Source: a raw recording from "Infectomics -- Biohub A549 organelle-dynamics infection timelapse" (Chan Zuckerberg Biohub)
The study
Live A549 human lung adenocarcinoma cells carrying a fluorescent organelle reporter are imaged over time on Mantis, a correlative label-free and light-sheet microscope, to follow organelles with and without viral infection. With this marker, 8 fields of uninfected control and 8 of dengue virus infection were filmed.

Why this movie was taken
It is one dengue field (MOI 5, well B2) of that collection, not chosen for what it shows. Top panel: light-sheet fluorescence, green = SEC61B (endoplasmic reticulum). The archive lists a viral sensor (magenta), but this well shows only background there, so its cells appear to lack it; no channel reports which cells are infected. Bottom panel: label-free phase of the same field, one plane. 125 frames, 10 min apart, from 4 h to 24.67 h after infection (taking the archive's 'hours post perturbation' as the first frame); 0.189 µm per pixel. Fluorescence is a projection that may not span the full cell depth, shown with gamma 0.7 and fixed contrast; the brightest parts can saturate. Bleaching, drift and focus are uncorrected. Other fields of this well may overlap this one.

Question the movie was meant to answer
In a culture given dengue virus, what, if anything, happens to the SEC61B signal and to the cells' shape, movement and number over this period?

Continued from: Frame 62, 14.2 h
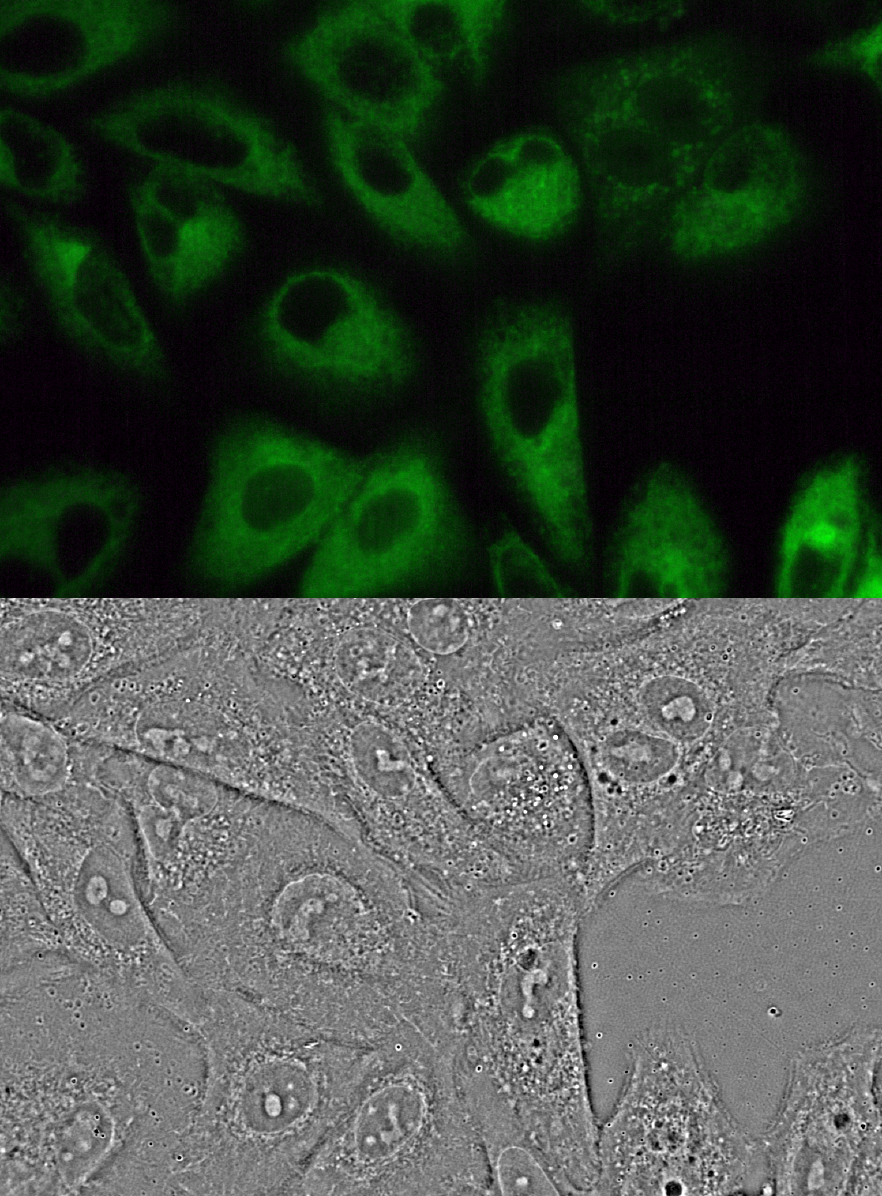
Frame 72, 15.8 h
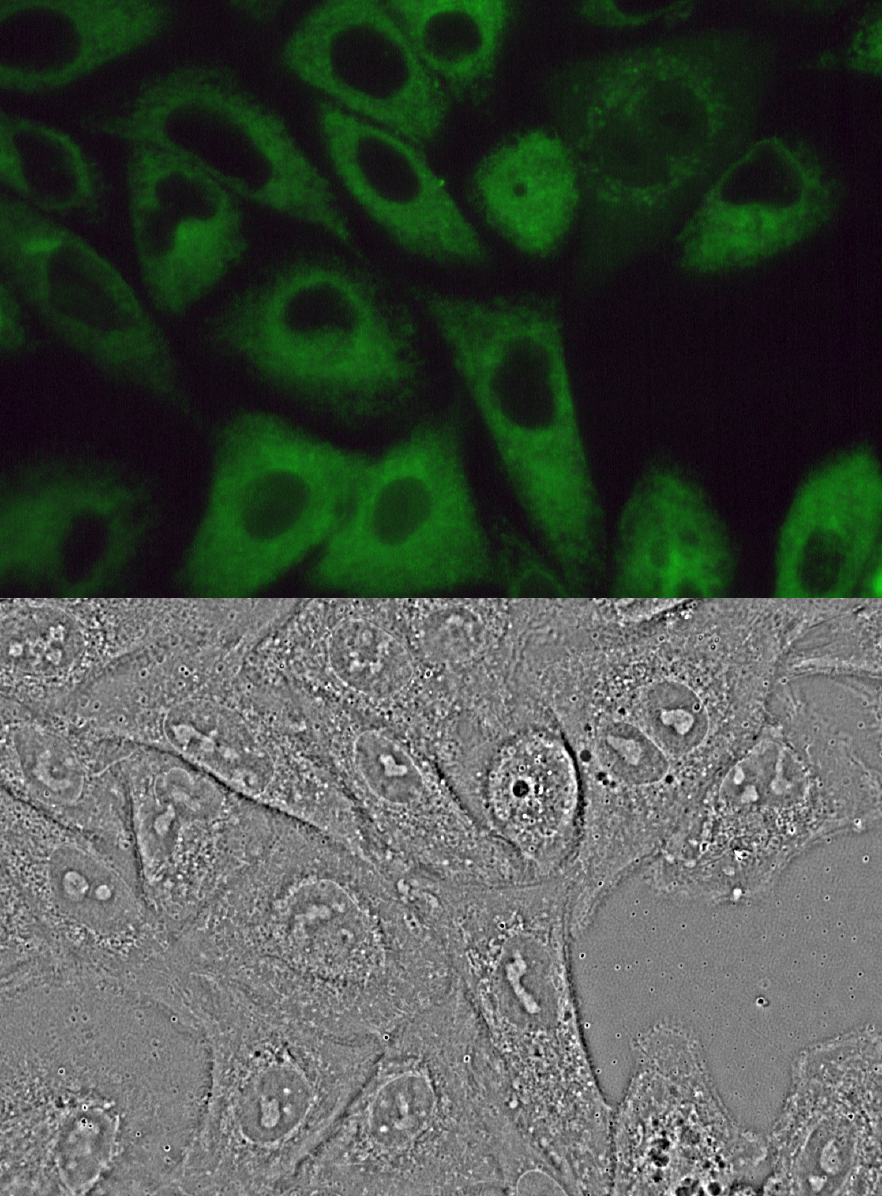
The granule-rich cell beside the dim binucleate cell is being reorganised from within as it rounds. It still has two SEC61B-poor nuclear gaps at 15.0 to 15.2 h. One then fades by 15.5 h, the other shrinks to a slit by 15.7 h, and by 15.8 h ER fills almost the whole body. Phase loses the nuclear outline inside a compact, sharply bordered cell. Mitotic entry with envelope breakdown is possible, but this cell's gaps have come and gone before and they vanish one after the other, so the nucleus may instead be moving out of plane; early death is not excluded. A round inclusion grows there from 15.3 h and matches the one small SEC61B-free hole, so it is probably a vacuole rather than remaining nucleus.

The neighbour of the slender migrating cell also gathers a dense cluster of vacuoles. Dengue stress or ordinary endolysosomal swelling could explain both, and uninfected cells in this experiment carry similar clusters. The slender cell's perinuclear ER patch disperses, probably with flattening. The central cell's ER spreads into a broad corner toward the sheet, away from the free edge. Clearer nuclear gaps elsewhere partly reflect a focus shift.

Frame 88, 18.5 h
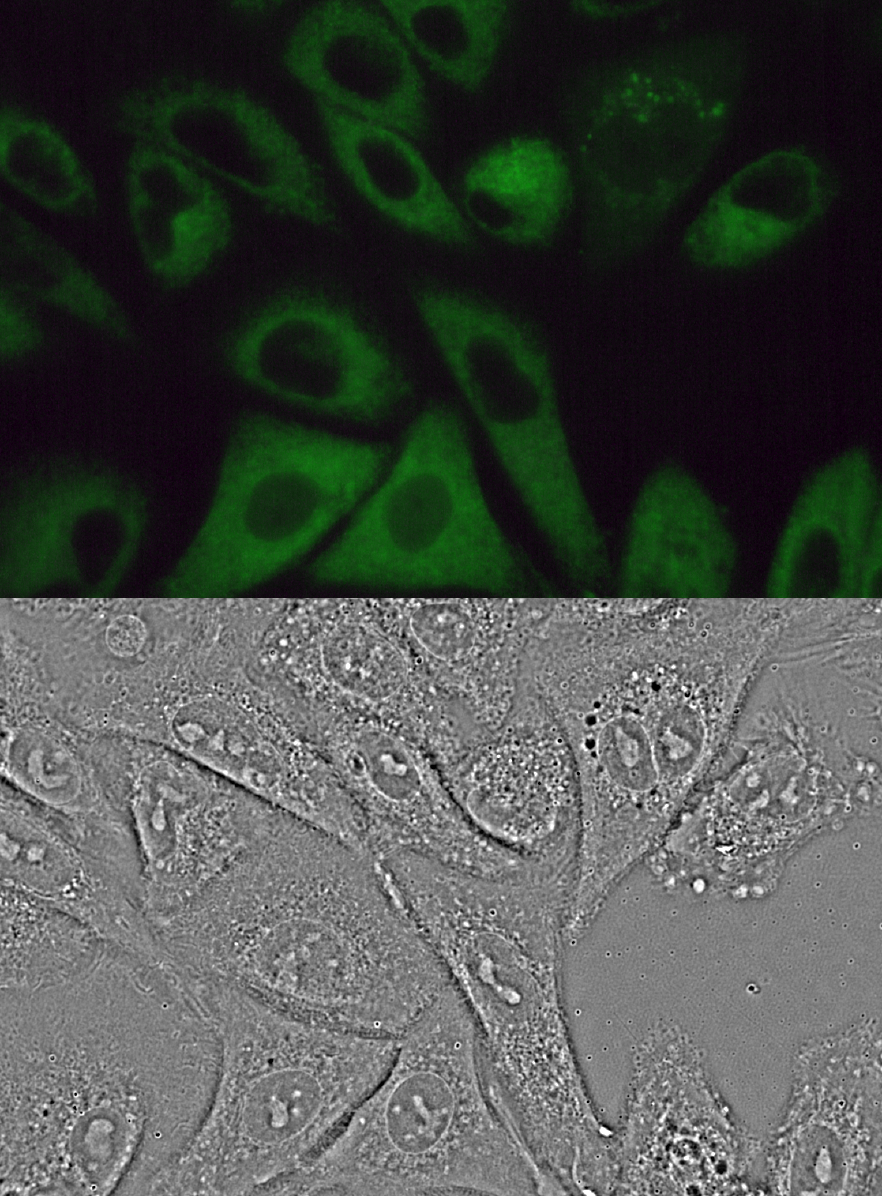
The granule-rich cell did not divide: over 2.5 h it stays one compact body, and by 18.5 h SEC61B again outlines a nuclear gap at one edge. Mitotic entry, which I suggested at 15.8 h, is therefore unlikely; its nucleus probably moved out of plane and back. Its vacuole enlarges until 16.3 h, splits into several by 16.5 h and is gone by 16.7 h. The central cell and one of the paired cells below also gain and lose vacuoles, again favouring endolysosomal swelling over lasting ER dilation.

The dim binucleate cell gathers its SEC61B puncta from rings around the nuclei into a brighter cap beside them from 17.2 h, where phase shows clustered vesicles. ER delivered to lysosomes or reorganised by virus could explain this, as could reporter aggregates or autofluorescence. Its neighbour at the free edge withdraws its lamella and bears rounded blebs along that margin from 17.0 to 17.2 h onward, suggesting retraction or early injury, although its nucleus persists. The paired cells' ER separates along their contact as they taper, probably under tension. The blur at 16.7 h is defocus.

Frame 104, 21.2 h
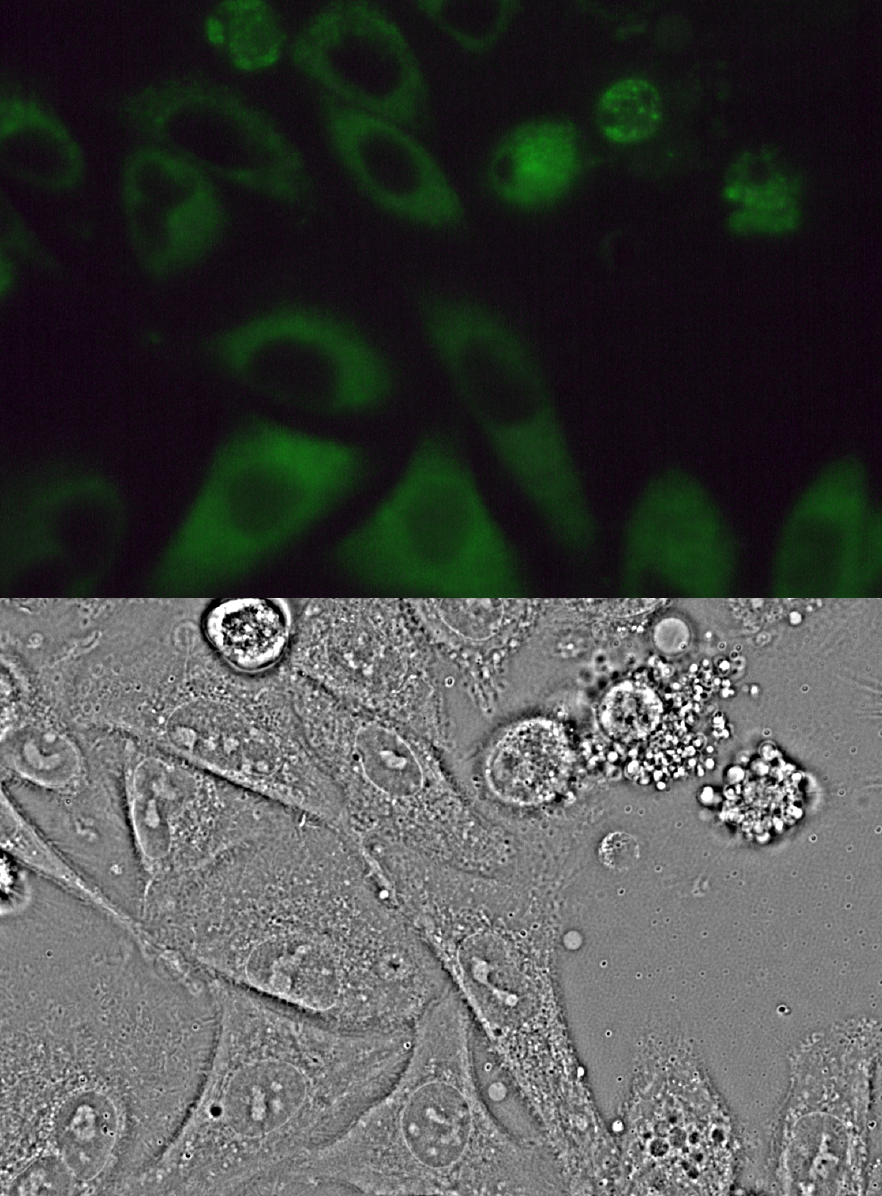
Cell death has begun: four cells collapse into blebs within two hours, which looks like apoptosis. The dim binucleate cell, still spread at 18.5 h, is drawing in on long fibres at 18.8 h and is a mass of large blebs by 19.0 h, probably as caspase-activated actomyosin contraction tears its cortex from the membrane. It sheds fragments and breaks into small vesicles; by 20.5 h SEC61B marks a compact, speckled sphere among them, probably residual condensed ER. A cell at the field's top edge starts blebbing at the same time, 18.8 h, and later becomes a smooth, rounded body. The binucleate cell's neighbour, blebbed along its margin before, stays spread with a clear nuclear gap through 20.3 h and bursts into SEC61B-positive blebs by 20.5 h, so early injury now fits better than simple retraction. On the far side of the sheet another cell leaves its place by 20.3 h, and a SEC61B-positive blebbed body stands at that edge from 20.5 h. Death is therefore not confined to the free edge.

The granule-rich cell rounds up as its nuclear gap shrinks, without clear blebbing. Most other cells keep nuclei and perinuclear ER, and one forms a vacuole that disappears by 20.3 h. Dengue could cause these deaths, but so could light damage or other stress, since an uninfected field also loses a cell this way at about 19.7 h. Dimming at 21.2 h is largely defocus.

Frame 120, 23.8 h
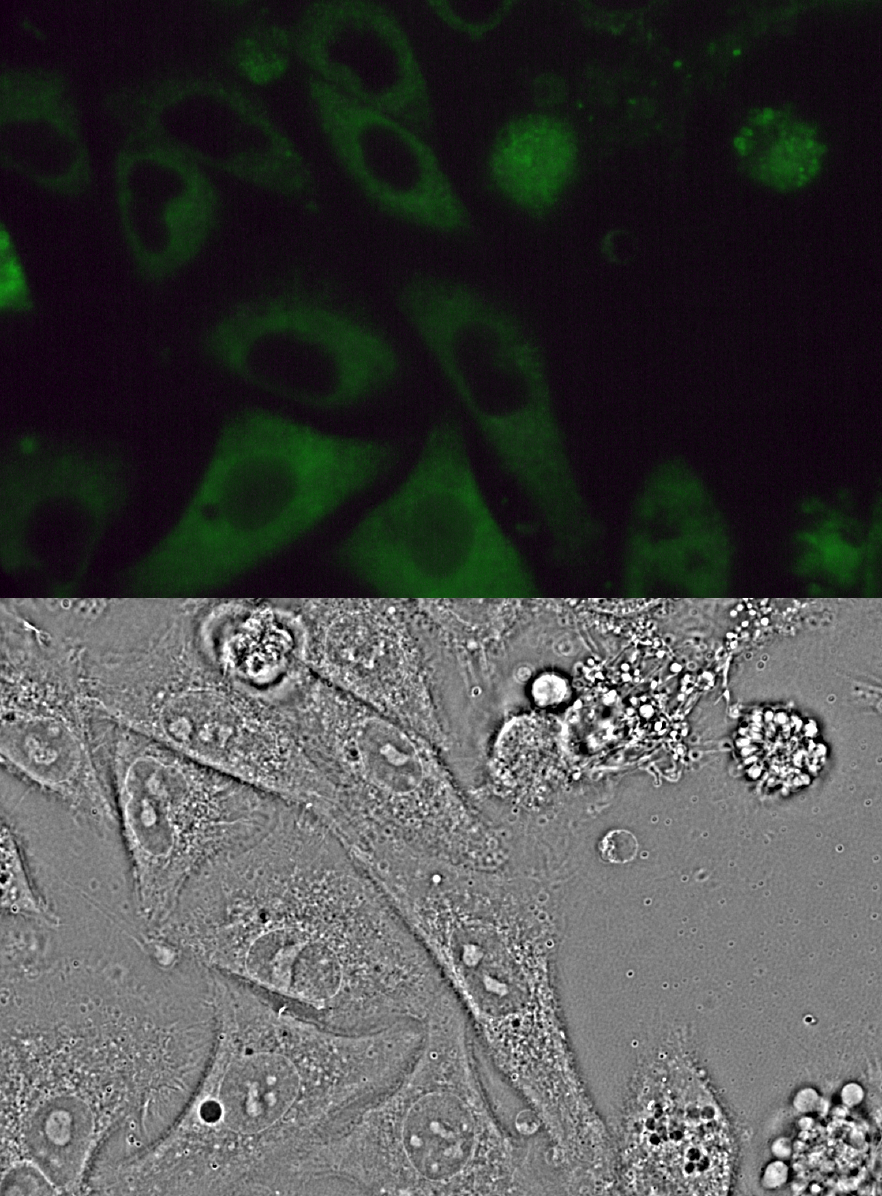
Another cell on the free edge enters death abruptly. The cell beside the vacuole-rich one still has a spread body, a phase nucleus and a SEC61B-outlined nuclear gap at 23.7 h. One 10-min frame later, at 23.8 h, it has collapsed into large blebs with patchy ER, as expected of apoptotic cortical contraction. Its vacuole-rich neighbour stays spread, with ER displaced around its vacuoles, so conspicuous vacuolation does not mark which cell dies first.

The dim binucleate cell's remains lose their SEC61B sphere by 23.0 h, while its vesicles disperse among thin strands, probably membrane tethers; this suggests late breakdown after apoptosis. The granule-rich cell loses its nuclear gap by 21.7 h and then its sharp phase border, while keeping SEC61B. Dying with its membrane becoming leaky is plausible, but re-flattening is not excluded. The top-edge rounded body turns coarse and dims, supporting death. The blebbed body on the far side of the sheet is a tight rosette at 21.7 to 22.0 h and is out of view by 22.7 h.

Most sheet cells keep nuclei and continuous perinuclear ER, so the damage remains selective. Deaths are scattered, so spread from cell to cell is not established; dengue is a possible cause, but infection status is unmarked.

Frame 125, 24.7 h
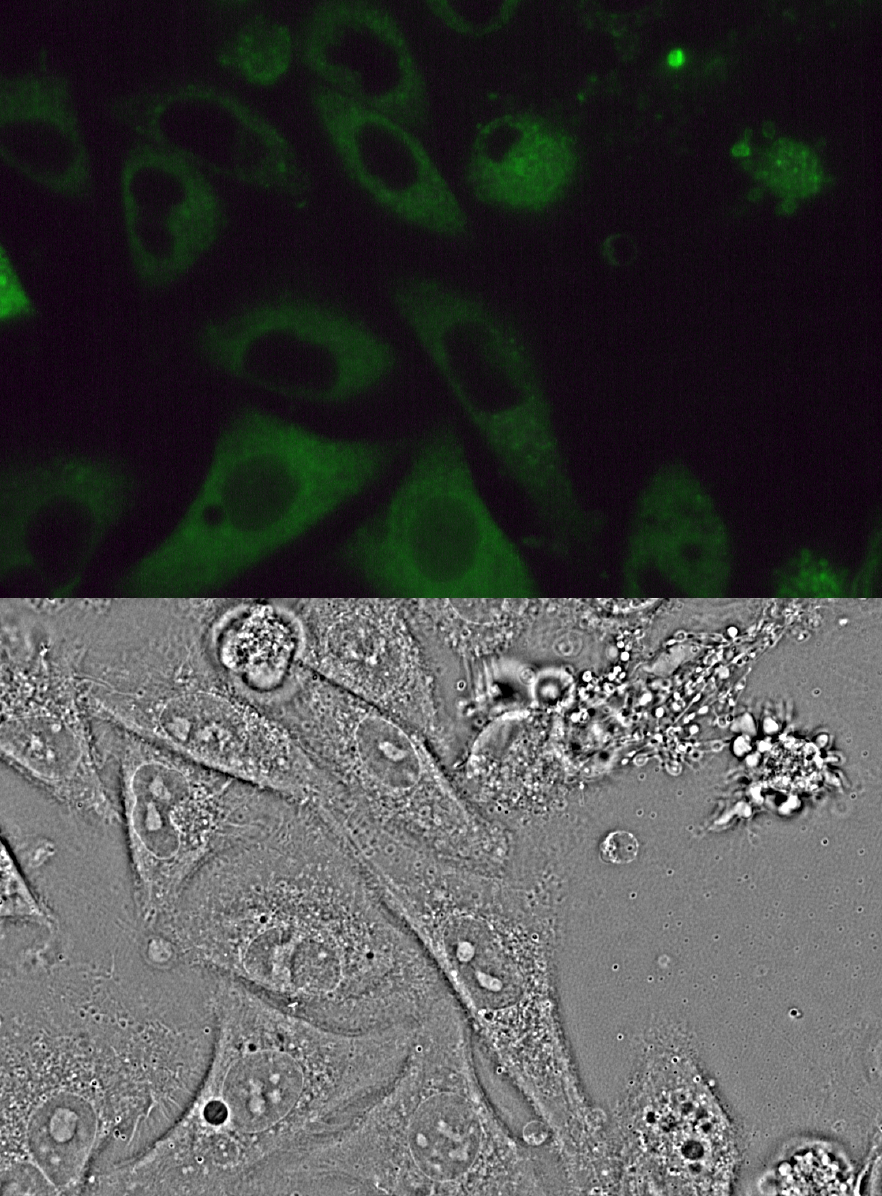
The dying free-edge cells are still actively reshaping as the movie ends. The earlier blebbed cell changes from a tight rosette at 24.0 h to large, irregular lobes from 24.2 h, and SEC61B outlines some of them by 24.7 h. ER membrane probably enters blebs as residual actomyosin contraction and pressure push them out. The newly collapsed cell stays blebbed as it draws down out of the field. In the granule-rich cell, a SEC61B-free gap returns at 24.2 h and widens to 24.7 h while the body broadens, and phase shows a curved outline beside it. That looks more like its nucleus coming back into plane, as before, than like death, though a vacuole is possible and its fate remains open. Puncta in the dim binucleate cell's remains give way to one intense spot, perhaps clumped ER or autofluorescent debris.

The vacuole-rich cell stays spread, and three of its vacuoles give way to one larger vacuole with a small one beside it between 24.0 and 24.2 h, suggesting fusion. Most sheet cells keep nuclei and perinuclear ER; the 24.3 h blur is defocus. Overall, early divisions gave way to selective late death without sheet-wide ER collapse. Infection status is unmarked here, and uninfected fields also lose some cells late, so dengue may contribute but is not shown to be the cause.

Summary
SEC61B marks the ER, which is continuous with the nuclear envelope and is where dengue proteins are made. From 4 h these A549 cells form a motile sheet beside open substrate, with dense perinuclear ER thinning toward flat lamellae. Four divisions are visible, separating at 5.8, 8.5, about 9.2 and 11.0 h, and a fifth is probable at the far edge at about 6.0 h with its sister out of view. In the divisions best seen, the cell rounds up, often on retraction fibres, ER reorganises around the former nuclear region, then outlines new nuclear gaps as the daughters flatten. From about 11 h several cells gain and lose vacuoles that exclude SEC61B, probably swollen endolysosomes. The dim binucleate cell and a top-edge cell collapse into blebs at 18.8 to 19.0 h, a free-edge neighbour and a cell at the opposite edge by 20.5 h, and another spread cell at 23.8 h, all resembling apoptosis. At 24.7 h most remaining cells keep intact nuclei and continuous perinuclear ER.

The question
The movie answers this partly. Surviving cells keep perinuclear, continuous SEC61B throughout (4.0, 14.2 and 24.7 h), with local displacement around vacuoles. In other work Zika and dengue gather ER into large perinuclear replication compartments, in Zika rising from about 16 h (PMC10754076); no such aggregate is obvious here. Typical cell signal falls to about a quarter of its start, and two uninfected fields fade about equally, so the fading is mostly bleaching or another shared effect, not evidence of dengue-driven reporter loss. The apparent ER spreading in the first hour is also shared and largely optical. Shape changes first through motility and mitotic rounding (5.7, 8.2, 10.5 h), later through vacuolation and blebbing (19.0, 20.5, 23.8 h). Cells stay motile, several moving along or onto the open substrate. Early divisions add cells and late deaths remove them, but traffic across the field's edges prevents a reliable net count. Late death is the likeliest dengue effect: five cells collapse here and at least four in another field of this well, against about three over three uninfected fields. These counts are by eye and come from few wells. In a dengue well whose cells carry the viral sensor, the sensor fills most nuclei by about 14 h and many cells die later, but which cells here are infected is unknown.

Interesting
1. Deaths begin at 18.8 h in two separate places and follow at both sides of the sheet, so they are not simply clustered at the free edge. The first cell had ringed its nuclei with SEC61B puncta by 14 h, but a similar binucleate cell in an uninfected field also gathers puncta and stays spread to 24.7 h. ER-phagy, prior stress or autofluorescence could explain them, and puncta alone do not report dengue or predict death. Caspase and lysosome reporters, NS3 or envelope staining and low-light controls would test it.

2. Vacuoles can be reversible and do not predict early death: the central cell clears a 6 µm vacuole within about two hours, and a vacuole-rich cell stays spread at 24.7 h beside cells that blebbed. Uninfected cells also carry vacuole clusters. I am confident of this behaviour, but not of the vacuoles' identity. Dextran uptake with LAMP1 or Rab7 could separate endolysosomes from swollen ER.

3. Daughters of the 8.5 h division rebuild nuclei divided by ER from the outset, and what is probably one of them remains lobed at 14.2 and 24.7 h. Imperfect chromosome segregation or envelope re-formation could cause this; lineage identity is only moderately certain. Nuclei crossed by ER also occur in uninfected fields, so this is probably an A549 trait rather than a dengue effect. Histone and lamin reporters would test it.

